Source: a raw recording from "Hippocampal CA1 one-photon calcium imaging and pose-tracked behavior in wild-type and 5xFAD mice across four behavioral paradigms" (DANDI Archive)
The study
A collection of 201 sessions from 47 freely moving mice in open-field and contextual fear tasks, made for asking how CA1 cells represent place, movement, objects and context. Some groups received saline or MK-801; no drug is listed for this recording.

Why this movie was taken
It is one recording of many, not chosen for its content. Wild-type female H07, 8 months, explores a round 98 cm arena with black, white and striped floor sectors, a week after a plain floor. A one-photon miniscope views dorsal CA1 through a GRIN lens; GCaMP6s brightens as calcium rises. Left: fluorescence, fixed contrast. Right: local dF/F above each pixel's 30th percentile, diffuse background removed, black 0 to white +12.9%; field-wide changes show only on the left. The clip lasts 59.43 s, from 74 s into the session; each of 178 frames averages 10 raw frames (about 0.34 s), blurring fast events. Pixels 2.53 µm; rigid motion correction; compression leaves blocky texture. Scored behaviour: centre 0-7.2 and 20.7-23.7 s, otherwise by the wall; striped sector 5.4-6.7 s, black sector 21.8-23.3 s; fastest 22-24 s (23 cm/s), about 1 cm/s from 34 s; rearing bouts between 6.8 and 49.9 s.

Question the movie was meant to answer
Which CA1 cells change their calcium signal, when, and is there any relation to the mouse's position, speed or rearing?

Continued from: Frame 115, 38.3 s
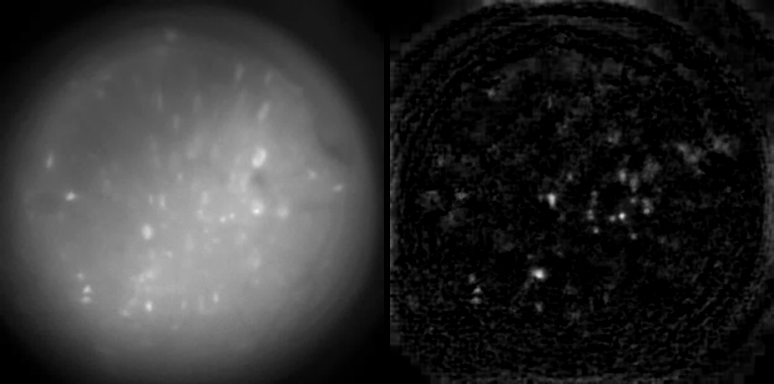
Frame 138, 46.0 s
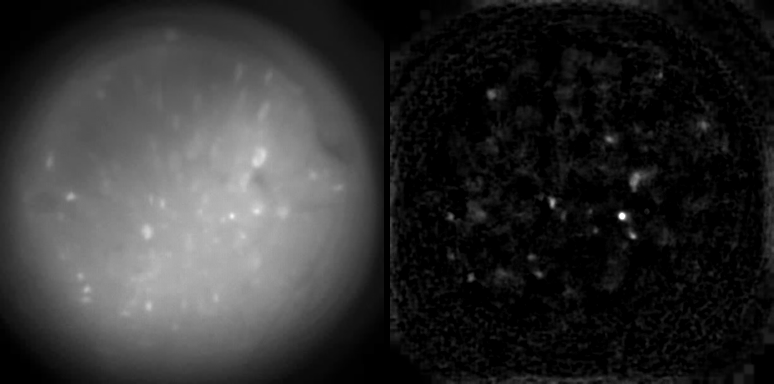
CA1 concentrates its activity in one strongly active cell while the mouse stays nearly still by the wall. The cell that overtook its small neighbour at 38.3 s fades to a faint spot by 41.0 s, then returns far more strongly at 41.3-41.6 s, standing out in raw fluorescence too. In raw fluorescence its excess over its surroundings then sinks by about a third by 46.0 s, although the dF/F display stays near its ceiling. Such a slow decline suggests continued but weakening bursts rather than one burst.

A cell just beyond it is bright at 39.3-39.6 s, eases, strengthens again by 42.0 s and then declines. Their shared rise suggests common input, but the second cell's earlier, separate peak argues against scattered light alone. An elongated source nearby also builds by 42.3-43.3 s and persists, while a compact cell farther out peaks around 43.3 s and is nearly gone by 46.0 s.

The lower-rim cell stays bright through 41.0 s before fading, so it probably fired repeatedly. Locomotor speed cannot explain these changes. The main cell's return falls within a rearing bout (40.4-42.3 s), but it stays active through the following gap and shows no new step in the bout at 44.5-45.9 s, so rearing alone does not set its level.

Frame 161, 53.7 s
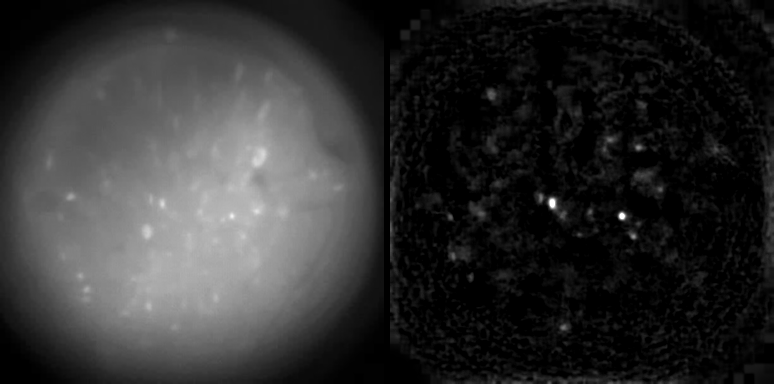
CA1 switches several cells on together during a rearing bout (48.3-49.9 s), and two of them then stay strongly active. The cell already dominant at 46.0 s rises again near 47 s, outside scored rearing, and remains bright. Across the middle, a second cell, at the position of one in the tight cluster of 19 s, is moderate until 48.3 s, steps up by 49.0 s to a plateau in raw fluorescence too, and holds it, as repeated bursts would produce; a small neighbour strengthens beside it.

A third cell, absent at 48.7 s, flares at 49.0 s and fades over about 4 s, consistent with a strong burst followed by clearance. At the same moment the cell that dominated from 13 to 24 s brightens again, then is gone by about 52.4 s. The later dominant cell's other neighbour dims, then peaks near 52 s, further evidence that it fires separately.

These near-simultaneous onsets begin within about 0.7 s of the start of the bout, so rearing, or something linked to it, could have triggered them. But both sustained cells outlast it by almost 4 s at near-zero speed, so neither ongoing rearing nor running maintains them; a place field here or internally generated activity could.

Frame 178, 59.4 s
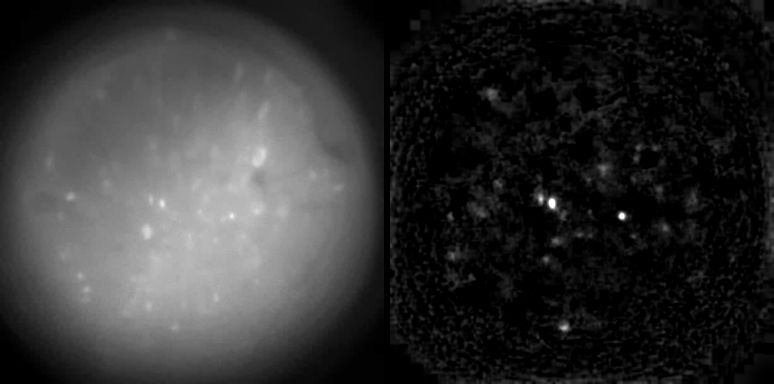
CA1 ends the clip with the same two cells strongly active while weaker partners come and go. The cell that plateaued at 49.0 s stays very bright throughout. The longer-active one dips around 55.7 s, recovers by 56.4 s and then eases again, so its firing probably continues in renewed bursts rather than as one slow decay.

Its separate neighbour peaks at 54.7 s and is gone by 58.4 s, while a broader source farther toward the rim rises by 56.4-57.4 s and then fades. The cell that flared at 49.0 s rises again, more weakly, at 56.4 s, together with the dominant cell's recovery. A lower-rim cell strengthens by 55.7 s and persists. At 59.4 s the plateau cell's small partner brightens, in raw fluorescence too, and two faint spots appear nearby, perhaps fresh bursts.

The mouse remains nearly still by the wall with no scored rearing, so neither behaviour explains this turnover, and cells that stepped up during rearing can fire without it. Field-wide fluorescence stays low. Across the clip, individual cells changed during running and stillness alike, whereas the diffuse field rose only around movement. Some cells may be place cells, but without repeated visits this minute cannot separate place from internally generated activity.

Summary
CA1 pyramidal cells combine entorhinal and CA3 input under strong local inhibition, which generally keeps most of them silent; GCaMP6s reports their bursts as fast rises and slower decays. Over this minute, small and changing sets of cells were active on top of a diffuse field signal that rose and fell with movement. From 0 to 12 s, groups handed over every second or so. One cell came on at 10.7 s, dominated from about 13 s until it tapered after 24.5 s, and rose again at about 29, 37 and 49 s. A tight cluster joined at about 19 s, during rearing and before centre entry, and three neighbours followed at 21.2 s. Around 31.9 s roughly ten small sources brightened together as the mouse sped up, then broke into a relay of single cells that continued once it had slowed. From 41.6 s one cell, joined by a second that stepped up at 48.7-49.0 s, held most of the activity to the end, while partners came and went. Raw fluorescence across the lens climbed by about 15-20% with the movements near 7 and 23 s and by about 10% with that near 33 s, then fell by about a quarter when the mouse stopped.

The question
The movie answers this partly. It shows which cells change and when: the cluster and dominant cell (22.2 s), the relay (35.3 s) and the final two cells (59.4 s). Speed relates clearly to the diffuse field, not to single cells. Two-second averages of whole-lens fluorescence rank almost exactly with speed when read about 1 s later (rank correlation 0.95), and a similar link appears in this mouse's plain-floor session and in three of four other mice. Single-cell onsets show no such relation, and several occur at about 1 cm/s (34.6, 36.3 s). Rearing occupies about 24% of the clip and contains about 22-25% of onsets, so no general relation is seen. Two adjacent cells near the middle are a candidate: they step up near 18.8, 36.3-36.6 and 48.7-49.0 s, all during rearing, but one then stays high for 10 s without it. Picked from over a hundred cells, this needs more bouts. The cell that switched on after stripe entry (5.7 s) fired again by the wall at 10.1, 13.4 and 17.8 s, so stripes are not required. Turnover continued within the wall zone; place coding remains possible but needs finer position and repeated visits.

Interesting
1. A few cells stay active for 10 s or more, including two during near-immobility. They could encode the current location or reflect sustained internal drive; some might be interneurons. I am confident of the persistence, not the cause. Deconvolved traces over repeated stops at different places, with cell-type labelling, would test this.

2. Neighbours sometimes rise together (about 19, 21.2 and 31.9 s) yet fade separately, and at 49.0 s well-separated cells switch on at once. This could mean shared input, or for close neighbours overlapping out-of-focus light. I am moderately confident that several are separate cells. Demixing, comparison of correlation against distance with shuffled controls, and two-photon imaging would test it.

3. The diffuse field follows speed, and many edge sources follow the field, while the side cells and rim pair also lose contrast slowly to the end. Summed neuropil and unresolved firing could produce the field signal. Blood flow is a rival: in running rats, CA1 blood volume peaks about 1.4-1.6 s after peak speed [PMC7713412], and in mouse cortex activity-independent GFP also changes with locomotion [PMC12119086]. Focus drift or bleaching may explain the slow loss. I am confident of the relation to speed but unsure of its source. A calcium-insensitive reference channel across many runs and stops would separate these.

